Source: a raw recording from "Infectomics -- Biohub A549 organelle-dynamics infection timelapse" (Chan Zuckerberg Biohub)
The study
The archive holds timelapses of live A549 human lung adenocarcinoma cells carrying fluorescent reporters, filmed in 3D on a combined label-free and light-sheet microscope, to follow organelles with and without flavivirus. With this marker there are 45 fields given dengue virus and 9 uninfected control fields.

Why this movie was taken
It is one dengue field (MOI 5, well A3) of that collection, not chosen for what it shows; it may be uneventful. Left panel: fluorescence, green = SEC61B (endoplasmic reticulum), magenta = pAL40 (viral infection reporter). From general knowledge, not the record, such reporters are anchored in the endoplasmic reticulum and move into the nucleus when cut by the viral protease. Right panel: label-free phase of the same field, one plane. 67 frames, 30 min apart, from 3 to 36 h after infection (taking the archive's 'hours post perturbation' as the first frame); 0.227 µm per pixel. Fluorescence is a projection that may not span the cells' whole depth, shown with gamma 0.7 and fixed contrast; the brightest parts can saturate. Bleaching, drift and focus are uncorrected.

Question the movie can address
Do the reporter's location, the endoplasmic reticulum and the cells' shape or number change over this period, and if so when and in which cells?

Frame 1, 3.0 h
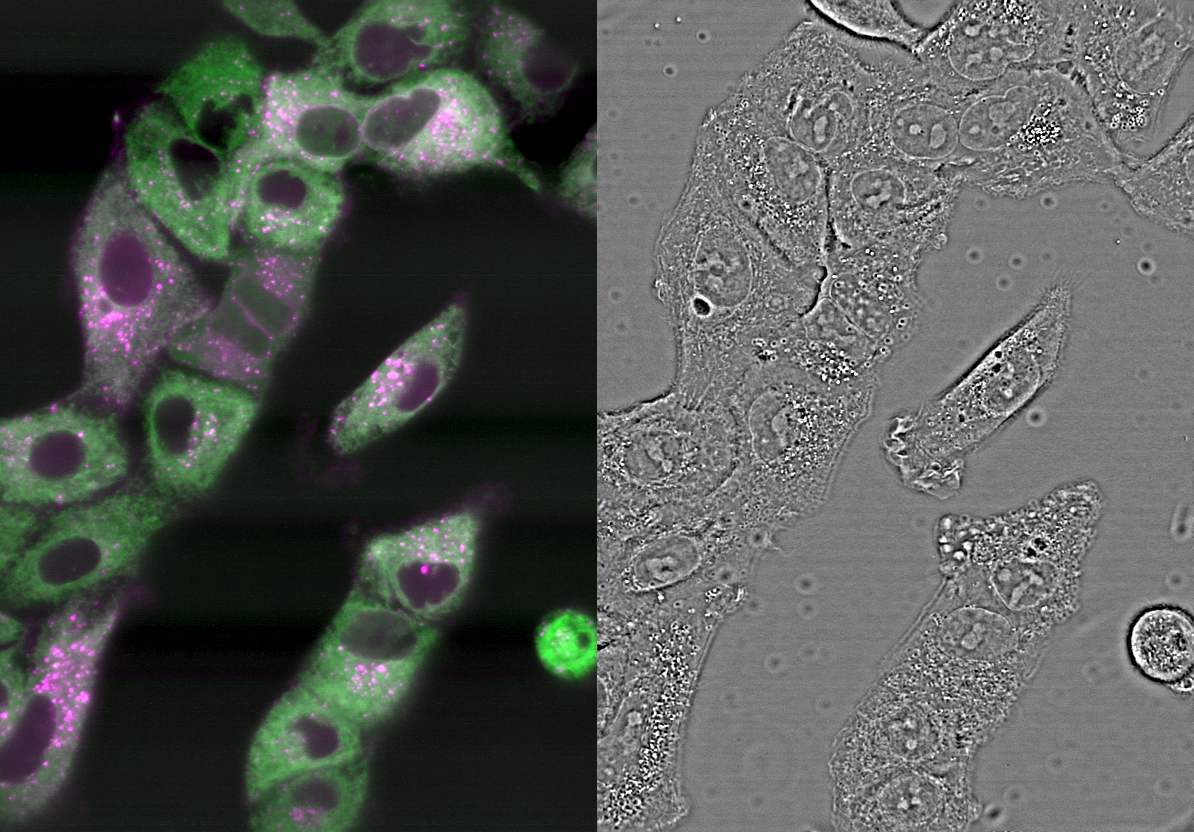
These A549 cells are lung adenocarcinoma epithelium, and SEC61B, a subunit of the ER's protein-conducting channel, marks the membrane dengue depends on. In other work, dengue's RNA is translated at the ER into one polyprotein, which the viral NS2B-NS3 protease and host enzymes cut, while ER membrane is remodelled into replication sites. The pAL40 reporter probably exploits that protease: tethered at the ER until cleaved, then free to enter the nucleus. The experiment therefore asks which cells build up protease activity, and what then happens to their ER and survival.

At 3 h, no cell shows clear nuclear accumulation of reporter. Most nuclei are darker than their cytoplasm, with only a faint pAL40 haze that could be leak or out-of-focus light. SEC61B fills the cytoplasm as a fine mesh and outlines many nuclear envelopes, as expected of intact ER. Reporter also sits in bright puncta, often clustered beside the nucleus, perhaps lysosomes or aggregates; they are not evidence of infection. Expression varies widely between cells, including a dim pair with nuclei facing across a shared border, possibly recent daughters. Most cells are spread, with clear nucleoli in phase; one lone spindle-shaped cell has a ruffled end, and one bright cell is rounded, either dividing or detaching.

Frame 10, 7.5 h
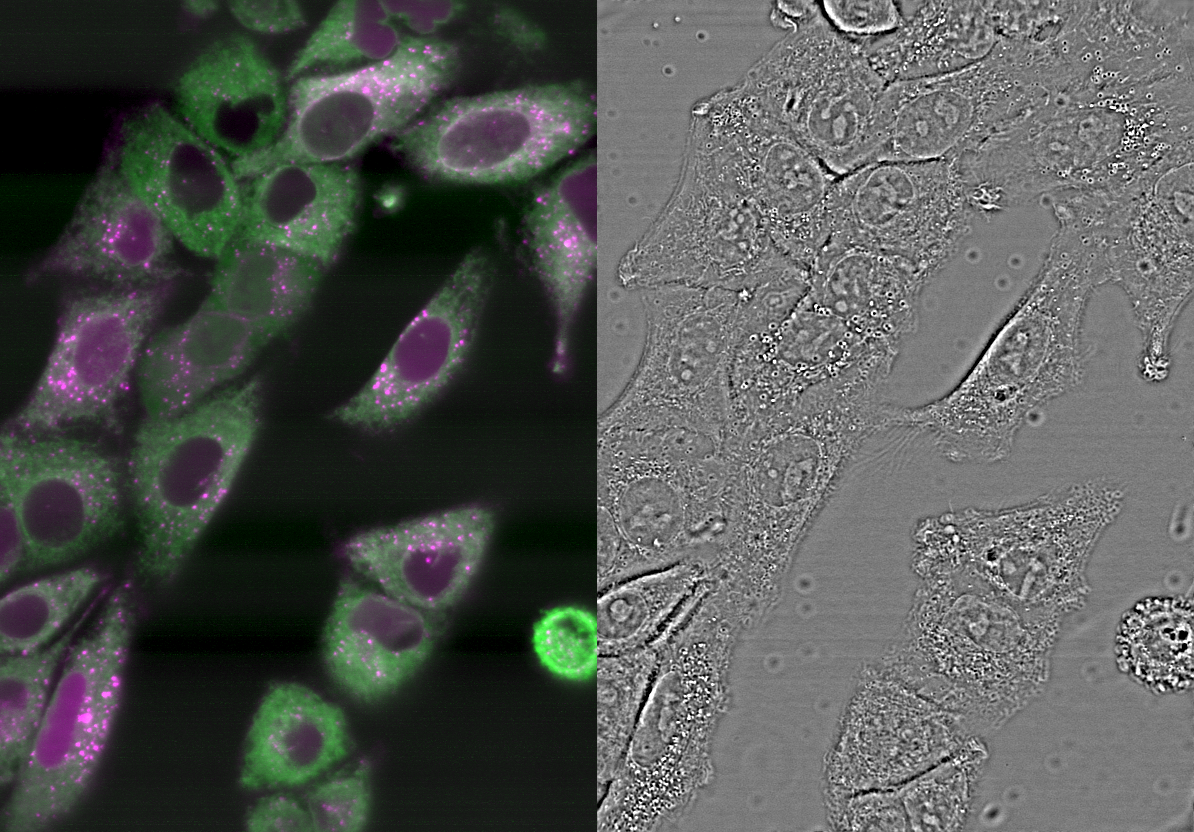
Several A549 cells now hold more pAL40 in the nucleus, possibly the first sign of viral protease activity. In the lone spindle cell the nucleus gains on its cytoplasm from about 5.5 h and is nearly level with it by 7.5 h; the elongated cell at the lower left goes further, from about half its cytoplasmic level to just above it, while SEC61B-rich neighbours keep dark nuclei. If cleavage is the cause, infection is unsynchronised. The timing is plausible, since a similar ER-tethered reporter began entering nuclei about 8 h after dengue infection of U2OS cells (PMC9640912), but variable expression or leak could contribute.

The reporter-rich cell on the left margin divides: it contracts and loses its nuclear outline near 5 h, then gives two daughters by 5.5 h. Their nuclear signal is weak evidence of infection, since the parent nucleus already carried some. A cell at the bottom divides between about 4.5 and 5 h, and one at the upper edge rounds at 6 h and has two daughters by 6.5 h whose nuclei then begin to fill, so these cells still cycle.

The spindle cell switches its ruffling end, then spreads and touches the epithelial sheet. ER mesh stays intact in spread cells. The bright round cell does not divide, and its surface alternates between smooth and blebbed, so it is probably poorly attached rather than mitotic; death is not shown.

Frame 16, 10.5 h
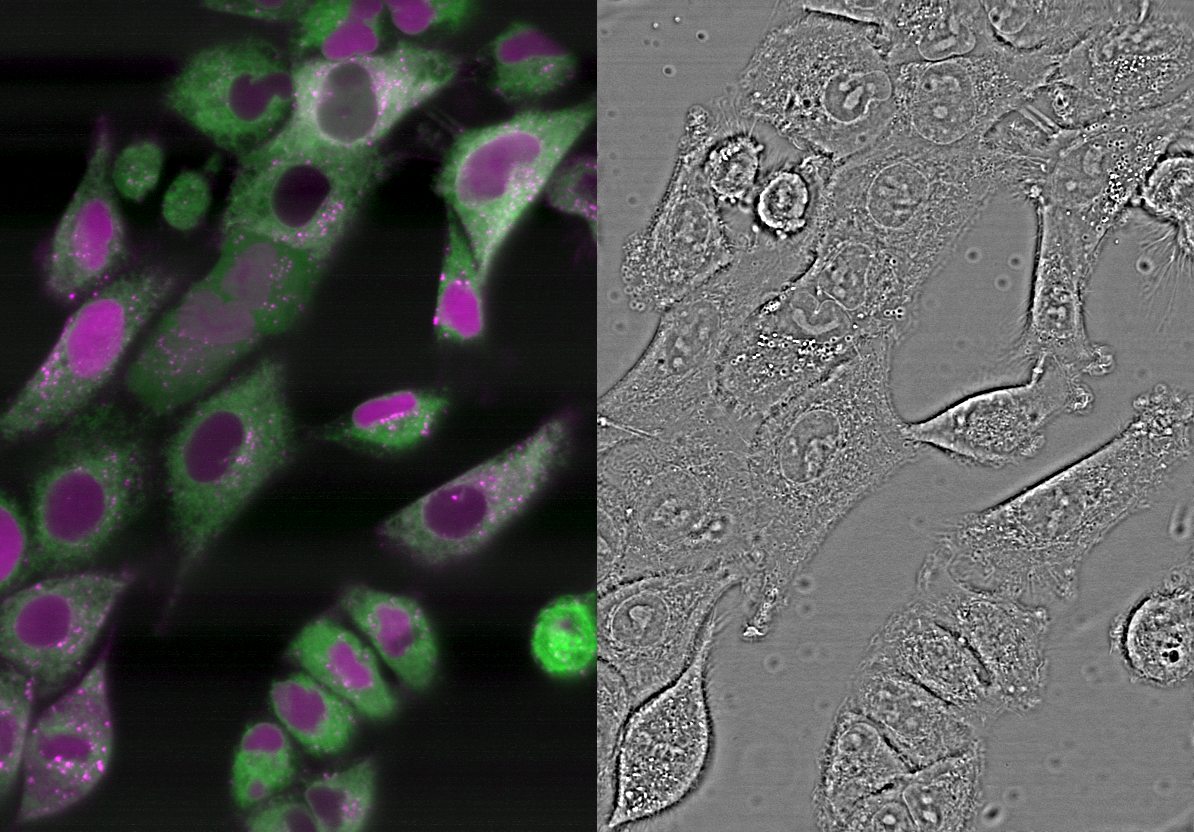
More A549 cells are sending pAL40 into their nuclei, yet they keep dividing. The spindle cell's nuclear signal overtakes its cytoplasm by about 8.5 h and rises until 9 h. It then rounds into metaphase at 9.5 h, with a dark chromosome plate and reporter spread through the cytoplasm, and by 10 h its two daughters have concentrated the reporter in their new nuclei. That fits a soluble, import-competent pool released when the envelope opens and then reimported, as cleaved reporter should behave.

Two cells in the lower cluster divide in turn, at about 8–8.5 h and 10–10.5 h, and the first pair's nuclei fill afterwards. A cell at the upper left, whose nucleus has crept up from well below its cytoplasm to about the same level by 9.5 h, divides too, leaving two small round bodies at 10.5 h. The bright elongated cell has drawn in and lost its nuclear signal, probably entering mitosis.

Division alone cannot explain the rise: undivided cells at the left and upper right also brighten, while a central neighbour stays dark. Protease activity is plausible but unproven. Interphase ER remains continuous, without obvious collapse.

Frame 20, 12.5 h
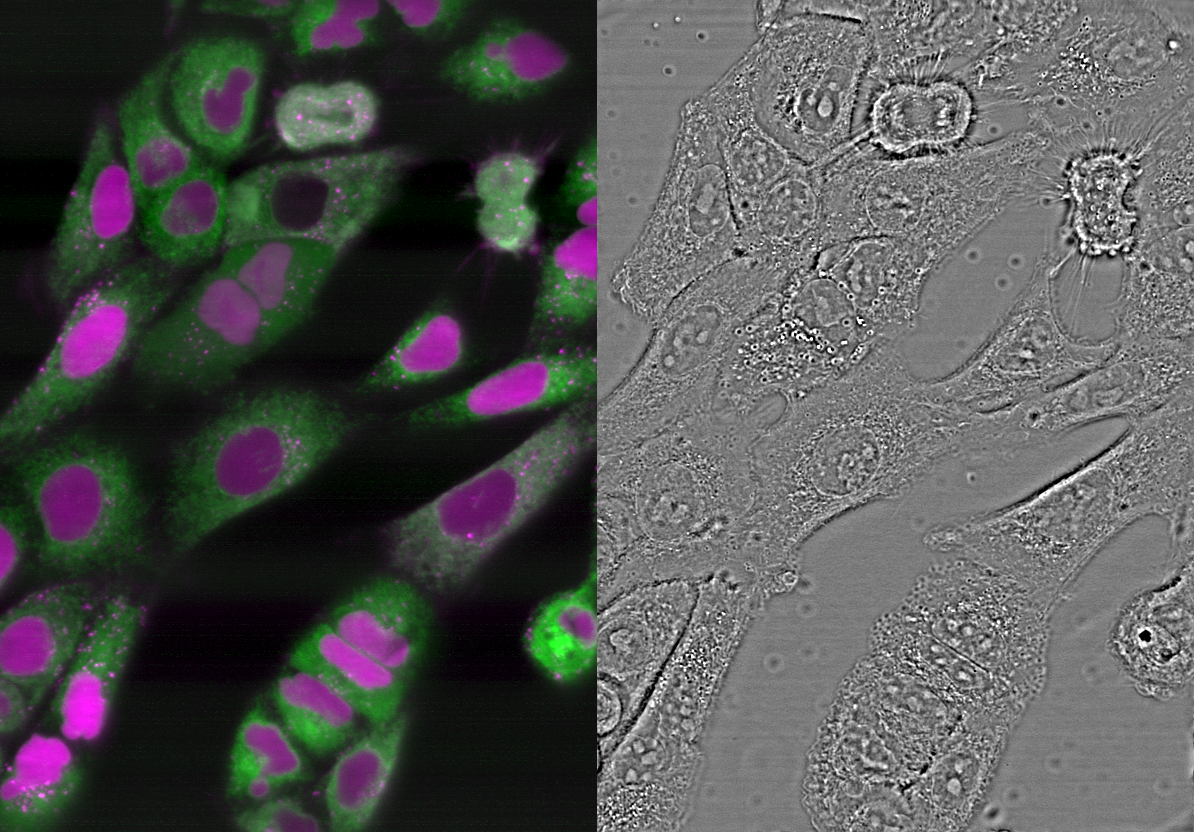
Reporter keeps accumulating in A549 nuclei, and mitosis keeps redistributing it. The drawn-in elongated cell did divide: by 11 h it is two daughters whose nuclei then become the brightest in the field. The two small bodies at the upper left spread into daughters whose nuclei go on filling. The lower cluster and the spindle cell's daughters brighten too, and the undivided dim pair fills its nuclei while its cytoplasm pales.

Two reporter-rich upper cells have intact nuclei at 12 h, but they differ: in one the nuclear reporter draws level with the cytoplasm by about 10.5 h and is about 1.4 times as strong by 12 h, while in the other it stays at about half. By 12.5 h the dark-nucleus cell is probably in anaphase and the filled one is furrowing, held by retraction fibres, with its nuclear pool dispersed through the cytoplasm.

The undivided cell below the centre brightens slowly while the dark central nucleus stays dark, so accumulation needs no division and remains cell-specific. This fits uneven protease activity, but an uncleaved or leaky soluble pool could behave similarly. Interphase ER looks intact. The bright round cell is now flattening, probably with a reporter-bearing nucleus, so it is alive.

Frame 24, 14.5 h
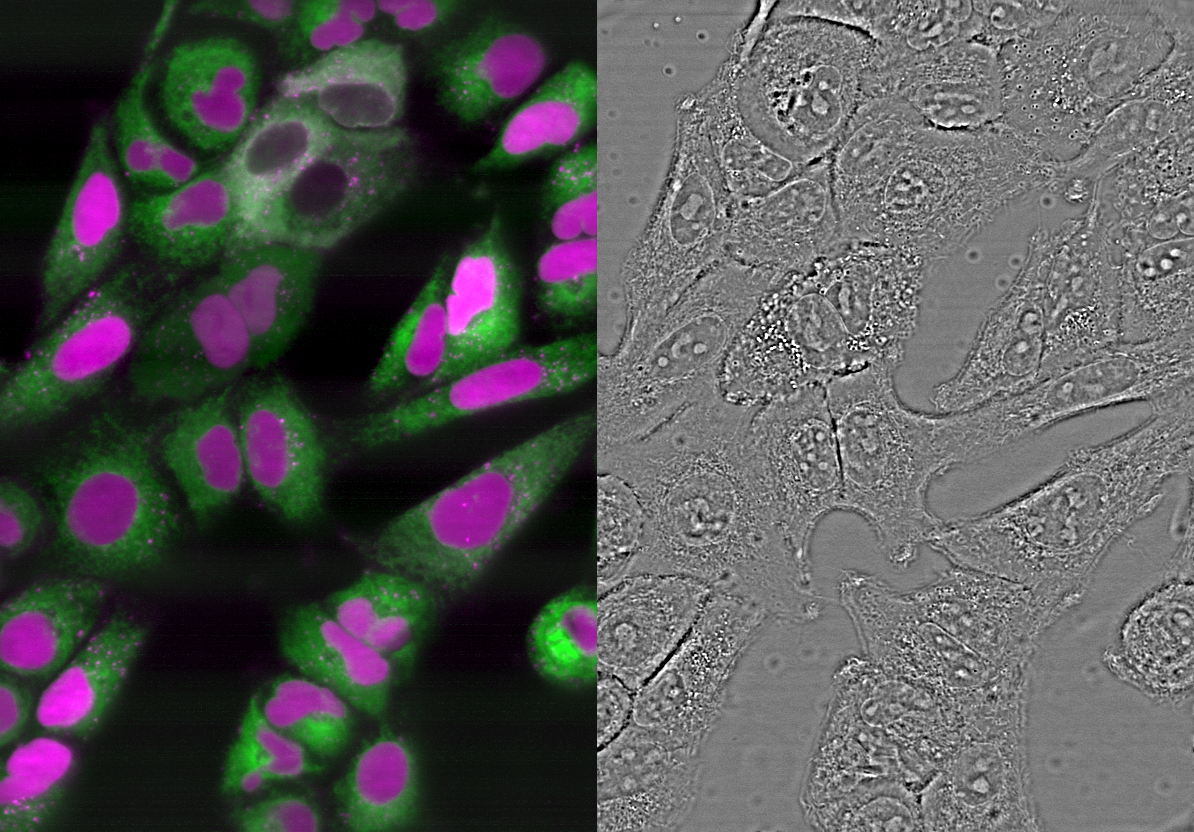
Two A549 cells that were dividing side by side now give opposite results, which separates reporter release from mitosis itself. The furrowing cell's daughters have concentrated pAL40 in their nuclei by 13 h, one becoming the brightest in the field, and the thin bridge joining them is gone by 14.5 h. The anaphase cell's daughters also rebuild nuclei by 13 h, yet these stay dark through 14.5 h while reporter fills the SEC61B-rich cytoplasm. Opening the envelope is therefore not enough. Probably the first lineage carries a cleaved, import-competent pool and the second holds its reporter at the ER, consistent with little protease activity, although no cleavage is measured here.

The slowly brightening cell below the centre divides as well: its nucleus is intact at 13 h, two daughters stand apart with reporter dispersed at 13.5 h, and their nuclei refill by 14 h. The undivided dark-nucleus neighbour stays dark. Interphase ER remains continuous, and no death is evident.

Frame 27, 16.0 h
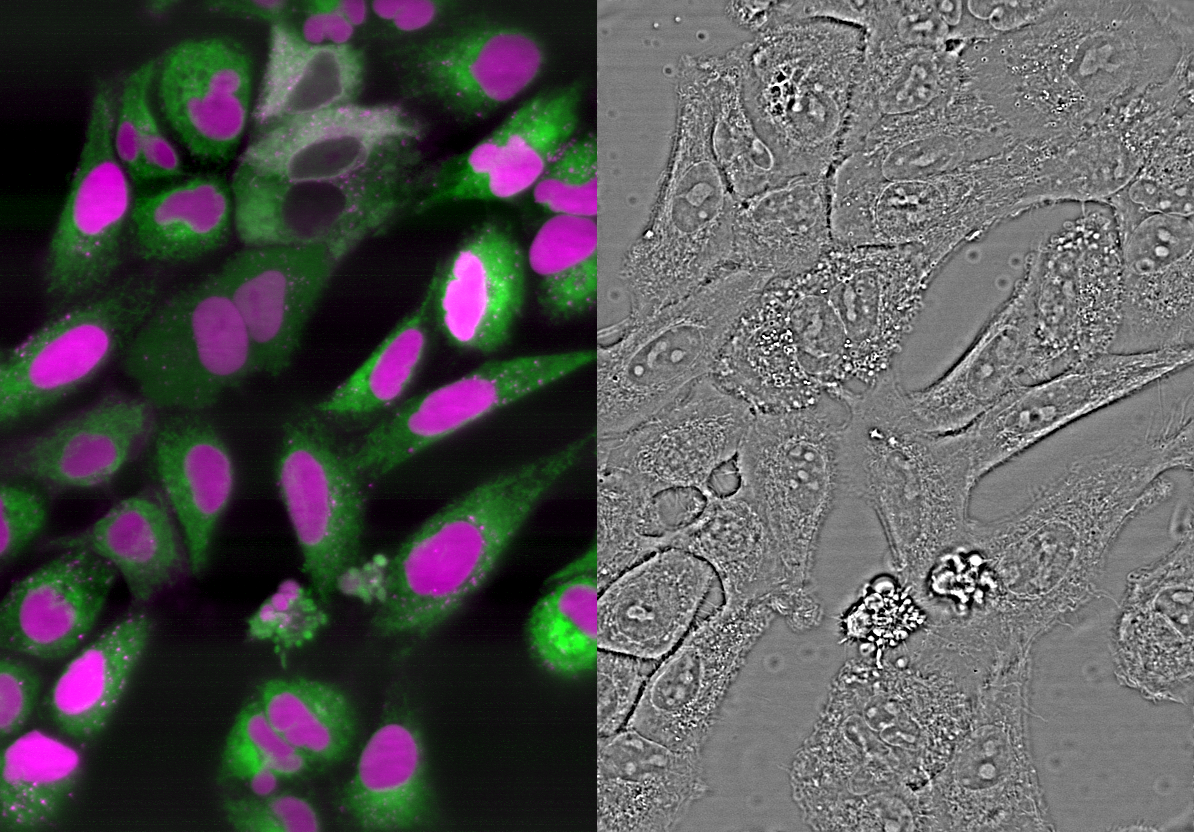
Two adjoining A549 cells in the lower cluster die together, the first clear deaths here. They are sisters from the division at about 10–10.5 h, so both fail some 4.5 h after birth. Both still have spread cytoplasm and reporter-filled, lobed nuclei at 14.5 h. By 15 h they have contracted into a blebbing mass with SEC61B-bearing ER in the blebs, and by 16 h they are two shrunken bodies. pAL40 breaks into small clumps in one and largely fades in the other. Rapid blebbing with probable nuclear fragmentation suggests apoptosis. Infection could be the trigger, but brighter neighbours survive, so reporter level alone does not predict death; the sisters' lobed nuclei and near-simultaneous collapse might reflect inherited damage or a faulty division.

The large undivided cell at the left divides: at 15.5 h reporter surrounds a dark chromosome region and ER is pushed outward into sheets and strands, then by 16 h two daughters have refilled their nuclei. This again fits an import-competent pool, whereas the three upper dark-nucleus cells do not fill. Surviving interphase cells show no obvious ER collapse.

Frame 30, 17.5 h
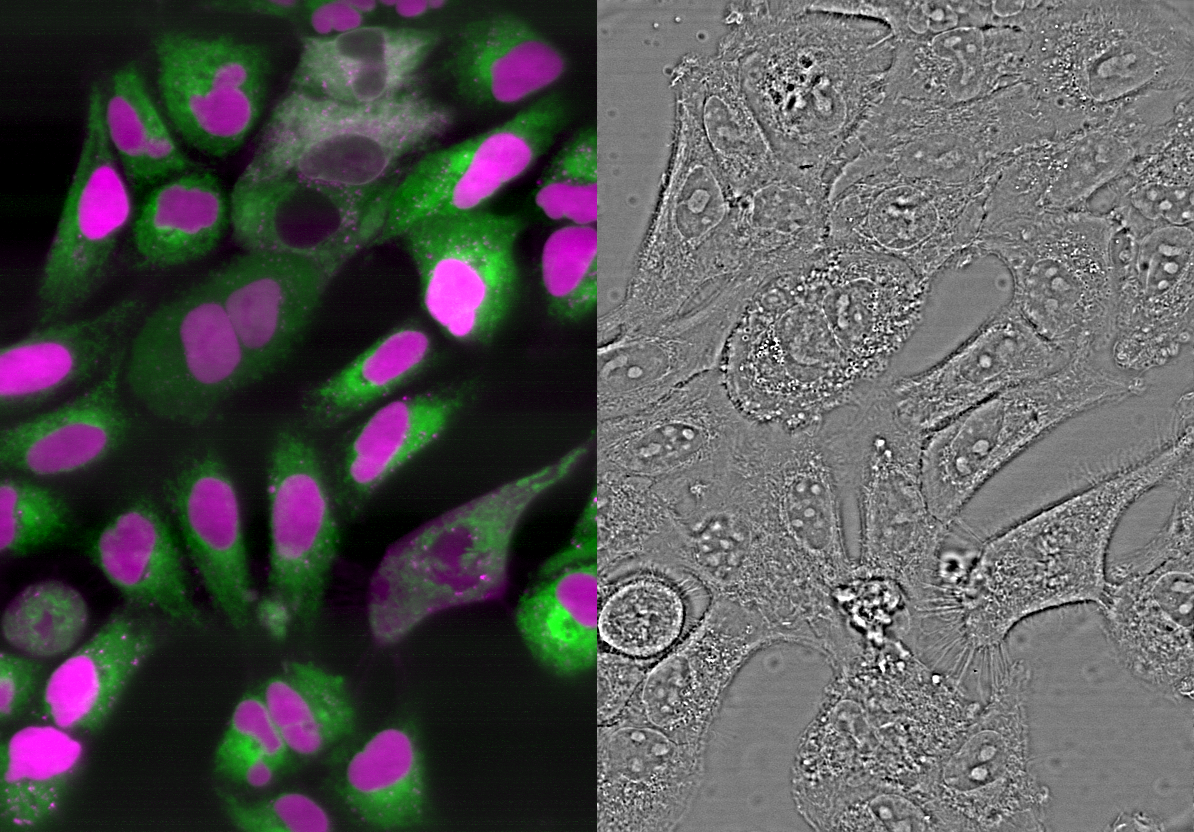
Two more A549 cells enter mitosis by 17.5 h, and one gives good evidence that its pAL40 pool is soluble. The large cell beside the dying pair keeps a reporter-filled nucleus through 17 h. Half an hour later the reporter is spread through its cytoplasm around an irregular dark area, probably the chromosomes, while retraction fibres anchor the shrinking edge. Reporter also fills a cell end with little SEC61B, so at least part of it is not ER-bound, as expected after cleavage, though leak remains possible. The other cell, at the left, rounds up with its reporter likewise dispersed.

The left-hand daughters from the previous division have respread and cleared reporter from cytoplasm into nucleus. The dead pair keeps disintegrating: one body briefly looks spiky, probably held by remaining attachments, before both shrink. The three upper dark-nucleus cells still have nuclei darker than their cytoplasm, and interphase ER shows no general collapse.

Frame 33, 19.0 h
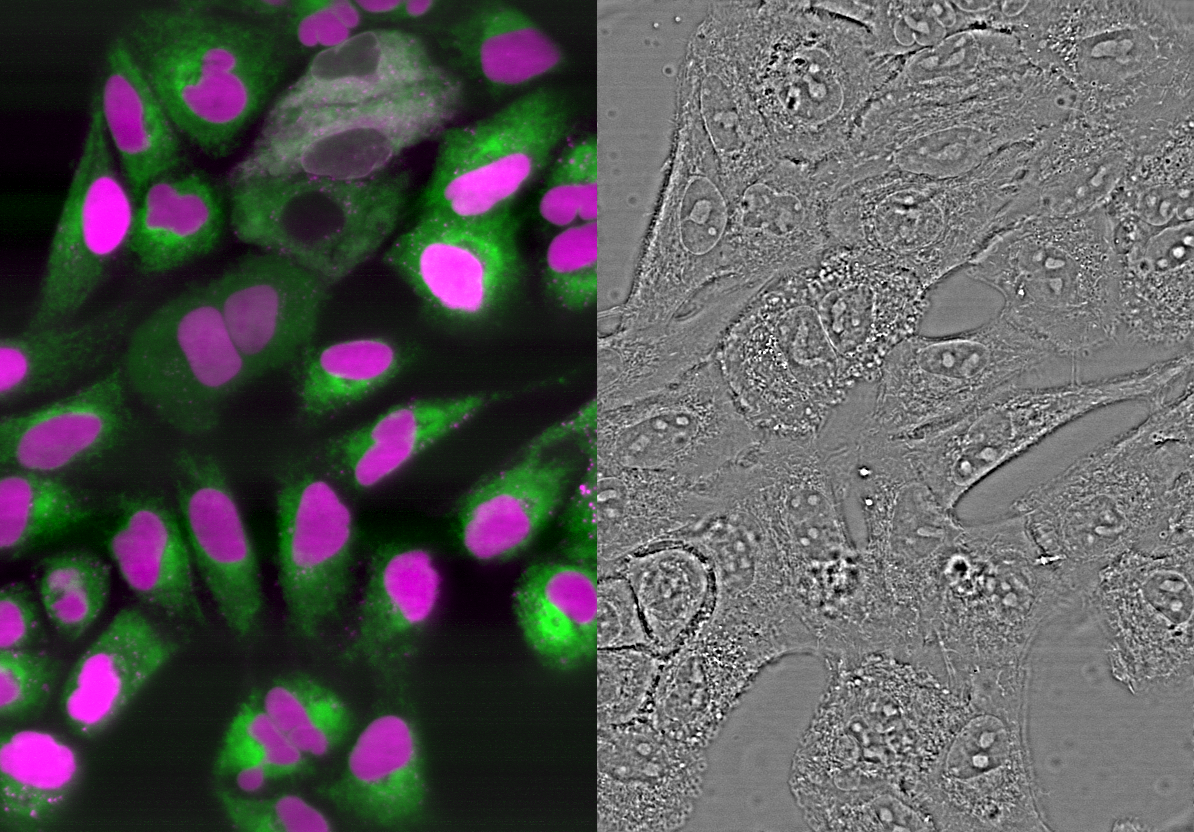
Both mitotic A549 cells complete division, and their daughters pull pAL40 back into new nuclei within about an hour. The large cell has split by 18 h, with reporter concentrating in each nucleus while some still fills the cytoplasm. By 18.5 h that cytoplasm has largely cleared, leaving SEC61B-labelled ER, and the daughters respread. This speed fits active import of a soluble, probably cleaved pool as the envelopes reseal.

The rounded cell at the left also divides by 18 h, but less cleanly. Its inner daughter rebuilds a lobed nucleus that by 18.5–19 h has bright and paler parts, perhaps separate compartments with unequal import. Chromosome missegregation could cause this, though overlap in projection is possible, and nothing links it specifically to dengue.

The three upper dark-nucleus cells still exclude reporter, so the cell-to-cell difference persists at 19 h. The dead pair's last SEC61B-bearing remnants fade, leaving two refractile clumps of debris against living neighbours in phase. No new death or general ER collapse is evident.

